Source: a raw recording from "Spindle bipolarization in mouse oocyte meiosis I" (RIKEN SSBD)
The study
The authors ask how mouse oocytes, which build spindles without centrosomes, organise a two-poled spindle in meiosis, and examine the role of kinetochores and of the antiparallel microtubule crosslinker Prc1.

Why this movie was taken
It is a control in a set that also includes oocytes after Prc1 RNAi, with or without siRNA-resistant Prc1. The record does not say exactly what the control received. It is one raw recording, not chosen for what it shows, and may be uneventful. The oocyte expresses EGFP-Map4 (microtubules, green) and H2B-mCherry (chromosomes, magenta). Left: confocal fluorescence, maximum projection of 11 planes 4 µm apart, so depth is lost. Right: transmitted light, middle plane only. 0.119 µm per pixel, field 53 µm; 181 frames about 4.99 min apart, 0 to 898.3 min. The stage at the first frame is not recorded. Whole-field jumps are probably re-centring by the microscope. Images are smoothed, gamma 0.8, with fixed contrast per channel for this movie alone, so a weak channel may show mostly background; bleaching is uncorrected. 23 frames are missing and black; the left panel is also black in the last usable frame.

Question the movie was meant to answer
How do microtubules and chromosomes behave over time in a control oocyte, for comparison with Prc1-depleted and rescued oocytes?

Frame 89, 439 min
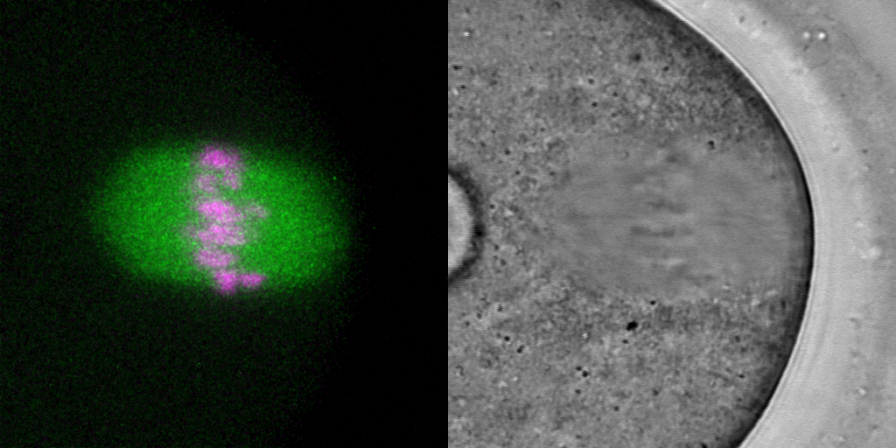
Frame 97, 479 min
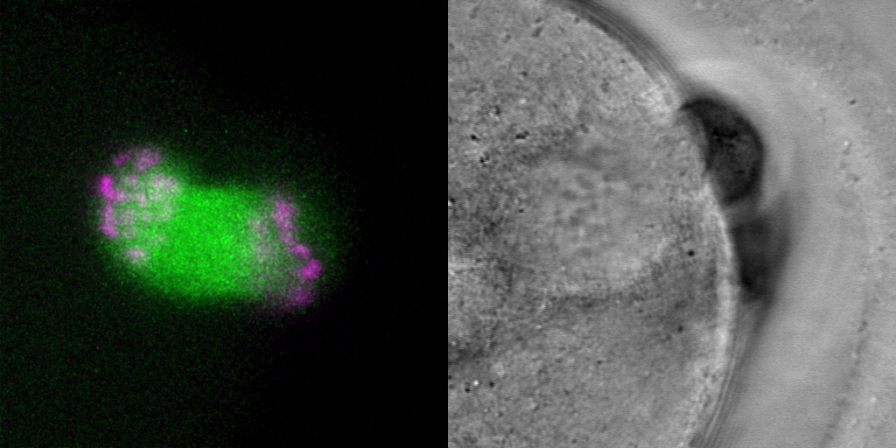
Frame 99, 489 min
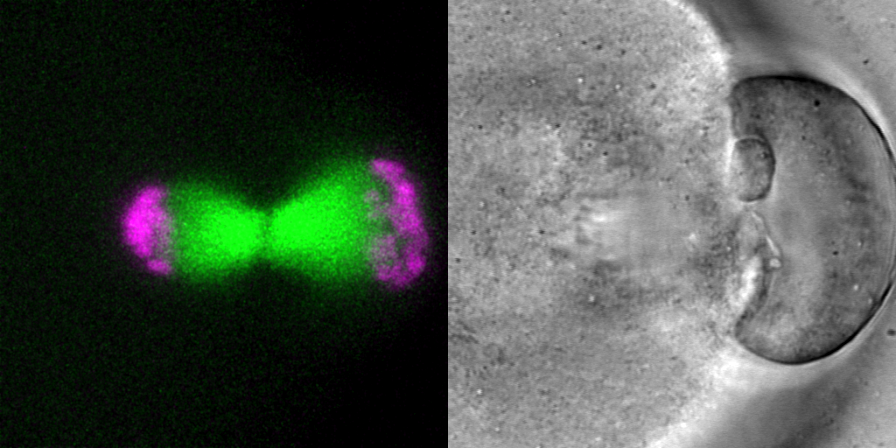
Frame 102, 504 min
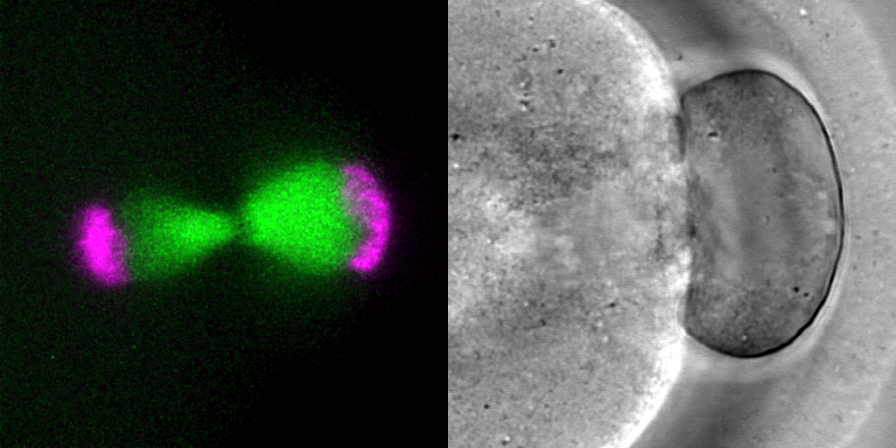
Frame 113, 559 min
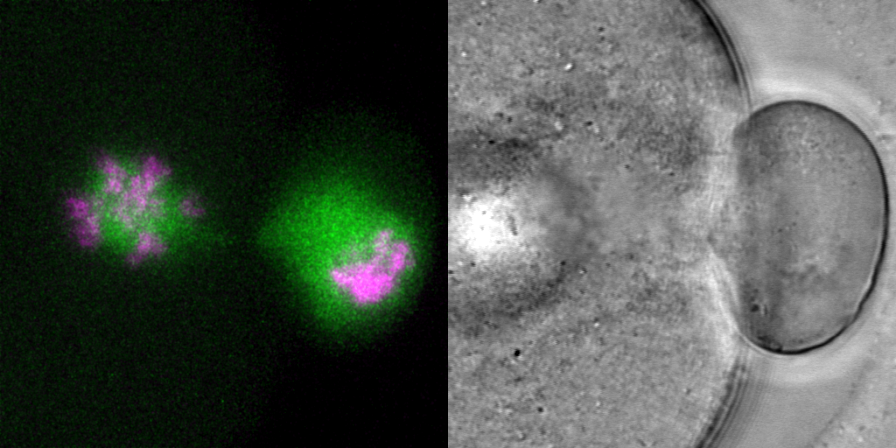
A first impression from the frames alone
Spindle may swivel relative to the cortex just before homologues part, then realign as the polar body forms. Seen: at 439 min the Map4 barrel (about 31 by 17 µm) points at the cortex. At 459 min it is a rounded patch about 20 µm across with face-on bivalents, so its axis has turned steeply out of the image. By 489 min the divided spindle again lies perpendicular to the cortex. My notes favoured rolling of the whole oocyte. Rough contact-sheet measurements argue against that alone: the spindle centre is about 17 µm from the visible cortex at 439 min and about 13 µm at 459 min. Rolling a spindle that points at the cortex toward the viewer should move its centre away from the visible edge. Inference: the spindle itself may turn oblique or tangential to the cortex shortly before anaphase, and swing back as one set enters the protrusion. That would resemble the rotation known from meiosis II anaphase. Changed focal plane or local cortical deformation could still mislead.

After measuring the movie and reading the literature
Egg spindle turns end-on just before dividing
In one control mouse egg of three eggs examined, the first division spindle turned from side-on to nearly end-on within about 20-25 minutes up to the moment chromosomes parted, then was side-on again as the polar body formed; whether it turned inside the egg or the egg rolled with it cannot be settled from this copy.

The test this claim needs, the spindle axis and the cortical normal in three dimensions, cannot be run: only a projection and one transmitted-light plane survive. What follows concerns 1 control oocyte; the turn was absent in the 2 other oocytes, one rescued and one Prc1-depleted.

A mouse oocyte normally carries its first meiotic spindle pole-first to the cell edge, then pushes one chromosome set out as a polar body. Here the spindle is side-on, about 29 um long, pointing at the visible cortex until 439 min. By 464-469 min its extent in that direction has fallen to 17-18 um and the edge-on plate has become a face-on field: 12 resolvable chromosome bodies become 21, then 29 as separation begins. The transmitted-light plane changes from lengthwise fibres to end-on dots, so projection did not create the turn. Most of it precedes separation. At 489 min the dividing spindle is side-on and perpendicular to the polar-body base.

Whether it turned inside the egg is unresolved. The first reader's distances are right: the centre nears the visible edge, 16.6 to 11.0 um, which excludes a simple roll of a radial spindle in the equatorial plane. A spindle of unchanged size so close to the edge should lie 57 degrees or more from the cortical normal. But allowing 2 um of error gives 36 degrees, and only 18 at the last frame before separation; modest shortening with the same slack removes the bound. The other oocytes did not shorten before onset, which helps it. Against it, the longest projected diameter drops only to 23-24 um, implying 45-50 degrees out of plane rather than 70-90, and Map4 and plate turn in plane by different amounts. The cortical circle shrinks from about 33 to 28 um, as if the imaged plane rose off the equator. A cell rolling by about 45 degrees would do that, carrying the spindle with it, though the implied depth is then tight for a radial spindle. The return is equally open, because frames 96 and 98 are missing and focus changes. Granule tracking had no power.

I put an oblique spindle at onset at about 65%, and a swivel above 30 degrees relative to the cortex at about 40%. Cause and mechanism are untested.

The source paper does not report the angle in the text read. PMC6168559 already describes cortical non-perpendicular meiosis I spindles at onset, several dividing asymmetrically after one pole anchors; rotation to perpendicular is established for meiosis II. Only the late turning from pole-first would be new, and one oocyte without its z-stack cannot establish it.

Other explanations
(1) Cell rolls about 45 degrees and carries a roughly radial spindle that also moves outward. For: circle fits away from the spindle fall from about 33 um to 28.3 um between frames 89 and 95; if the cell radius is 33 um this places the spindle 17 um out of the equatorial plane at 44 degrees elevation, close to the 45-50 degrees out-of-plane tilt estimated from the longest diameter. It also explains the out-of-focus polar body at 97 and the side-on return. Against: the implied 3D depth, 8.8 um, is too shallow for a radial spindle 29 um long unless it shortens or the cortex bulges; the axis also turns in plane. About 35%. (2) Pure roll of an already oblique spindle off the equator. Frame 26 fitted radius 36.2 um, giving a start elevation of 42 degrees and end of 53; at 40 um, 54 and 59. Such radii give little change of elevation, so explain a tangential spindle but only a small roll about the cell centre. About 20%. (3) Pure roll of a perpendicular equatorial spindle with no outward movement: predicts recession, but it came 5.6 um nearer; under 5%. (4) Shortening alone: plate would stay edge-on; under 5%; some shortening or spreading with the turn is not excluded, since the source Methods describe shrinkage of the microtubule mass at onset. (5) Local cortical deformation alone: does not turn a plate face-on; under 5%. (6) Return by whole-cell rolling or polar-body deformation, not spindle swing: about 50%.

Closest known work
PMC6168559 (opened) is nearest: most mouse MI spindles start anaphase perpendicular, but cortical non-perpendicular ones (>10 degrees) are described, with midzone-to-cortex distance 7.1 um (n=14) versus 23.8 um when perpendicular (n=16); in n=13 one pole anchored after onset and the division was asymmetric (Fig. 8f, Movie 33). It cites Elbaz 2010 (not opened) as suggesting a metaphase I spindle parallel to the cortex that rotates 90 degrees after anaphase. Same: oblique spindle near the cortex and asymmetric outcome. Left as new, if real: a pole-first spindle turning oblique in the 20-25 min before onset, not described in passages read; its size and migration analysis kept only spindles staying horizontal. PMC8448345 (opened) and PMC3179692 (opened): parallel-to-perpendicular rotation in meiosis II anaphase, not meiosis I. PMC7341875 (opened): spindle speed in MI; no passage on rotation or tilt found.

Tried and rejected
Granule block matching for roll: median correlation 0.31-0.36 both in quiet frames 82-88 and in 90-95, so no power at 5 min sampling. Oil droplet: rim-to-cortex gap roughly 40 um then 37, but it lies near or beyond the cell centre, its darkest pixel is noisy and it leaves the field. Circle fits of frames 97-102 invalid, distorted by the polar body. Rigid-ellipsoid reading of 70-90 degrees out-of-plane tilt, used in my first draft, withdrawn after a check. The 57-degree bound is kept only with its sensitivity. Projection artefact: the maximum projection alone could hide depth and overlap, but the independent single plane shows the same turn; the projection does prevent measuring the 3D angle. No averaging over frames was used. Missing frames 96 and 98 hide the return.

